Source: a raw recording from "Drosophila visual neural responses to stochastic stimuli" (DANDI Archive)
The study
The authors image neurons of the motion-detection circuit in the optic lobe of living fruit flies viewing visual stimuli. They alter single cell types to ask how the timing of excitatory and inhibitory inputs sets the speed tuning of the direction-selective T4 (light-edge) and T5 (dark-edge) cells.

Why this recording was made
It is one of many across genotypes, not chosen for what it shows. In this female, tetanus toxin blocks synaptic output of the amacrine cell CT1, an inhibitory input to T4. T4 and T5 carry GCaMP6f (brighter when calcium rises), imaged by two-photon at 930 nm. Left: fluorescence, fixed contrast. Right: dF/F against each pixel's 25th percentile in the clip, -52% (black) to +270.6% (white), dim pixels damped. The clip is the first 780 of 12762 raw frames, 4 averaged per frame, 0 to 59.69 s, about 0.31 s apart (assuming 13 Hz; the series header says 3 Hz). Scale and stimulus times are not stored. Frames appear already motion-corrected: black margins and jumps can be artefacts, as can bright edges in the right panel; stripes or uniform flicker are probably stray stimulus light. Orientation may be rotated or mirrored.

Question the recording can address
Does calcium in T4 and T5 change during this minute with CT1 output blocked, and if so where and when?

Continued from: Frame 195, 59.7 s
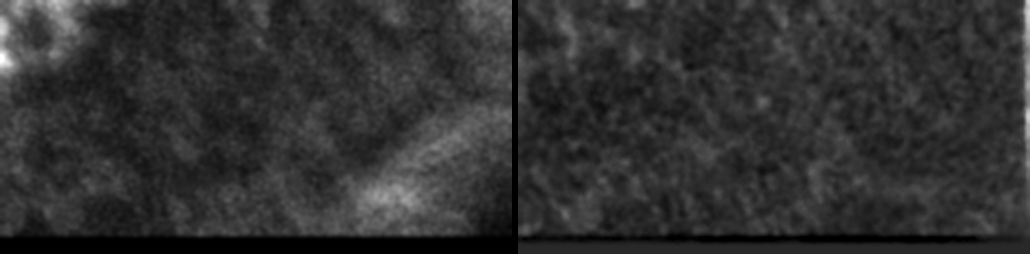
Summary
T4 and T5 compare excitation and inhibition from neighbouring points in visual space, which makes each cell prefer one direction of light-edge or dark-edge motion. Both normally receive inhibition from CT1 (PMC7069908), whose vesicle release is blocked here by tetanus toxin. GCaMP6f labels a dense oblique band, clumped processes around a dark-centred ring, and sparser processes between them; their identities remain unassigned.

The cells stay near their own baseline for most of the minute, notably at 8.3-8.6, 17.8-19.4, 24.3-28.3 and 36.3-39.1 s. Brain movement causes most of the larger apparent changes (2.8-6.8, 20.9-21.8, 29.5, 33.2-35.1 and 39.7 s), which largely vanish when sideways displacement is allowed for. The patch at 0.3-1.2 s and the spot at 9.2-9.8 s are the same place at the same depth, so probably focus. Brief rises that do not vanish occur among the sparse processes: a compact patch at 31.7 s, a beaded cluster at 46.8 s, a shared rise of several processes at 48.0 s, which is the strongest, and an open ring of beads at 49.8 s. Each is over within about a second. The 12.6, 14.5, 39.4 and 40.9 s rises are uncertain. Activity is low again by 59.7 s. All times assume 13 Hz.

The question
Yes, in part. Calcium very probably rises briefly and locally at 31.7, 46.8, 48.0 and 49.8 s, each time in both raw fluorescence and dF/F, over one to three frames and with almost no matching dimming. The 31.7 and 48.0 s rises share one site. The 14.5 s event is weaker, and the 40.9 s event may equally be a focal shift. The band and clumps show no convincing response, and nothing is sustained or widespread. Movement could hide small responses, and a baseline from the same clip would hide a steady offset. Four other recordings from the dataset, two with CT1 blocked and two genetic controls, show broader activity, so CT1 block alone does not explain the sparseness here. With one fly per recording and differing fields of view, no effect of CT1 block can be inferred.

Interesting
1. The beads at 49.8 s form an open ring with a tail. They could be varicosities of one terminal arbor, or neighbouring cells depolarized together. I am fairly confident of a calcium rise, but not of cell identity, and the band changes form more than usual at that moment. Sparse labelling, with a calcium-insensitive red marker to control for focus, would separate these.

2. In the four other recordings, activity clusters at similar times, at about 12-14 and 33-36 s in all of them and about 24-26 and 46-48 s in most, which suggests a shared stimulus schedule. Here the time course does not follow theirs, but the 46.8 and 48.0 s rises, and the uncertain one at 12.6 s, fall in or close to those windows, while 31.7 and 49.8 s do not. Part of this activity may therefore be visually driven and part spontaneous; my confidence is low. Aligning the full recordings to stimulus times, with repeats and darkness, would test it.

3. The brain repeatedly moves and returns, drifting over about two seconds before 35.1 s and recoiling within 0.3 s at 40.0 s. Movement is well supported; a muscular cause is a guess. In other work, active behaviour sharpens the spatial tuning of Tm9, an input to T5 (PMC8371135), so movement might accompany real modulation. Filming the body during volumetric, two-colour imaging could test both.

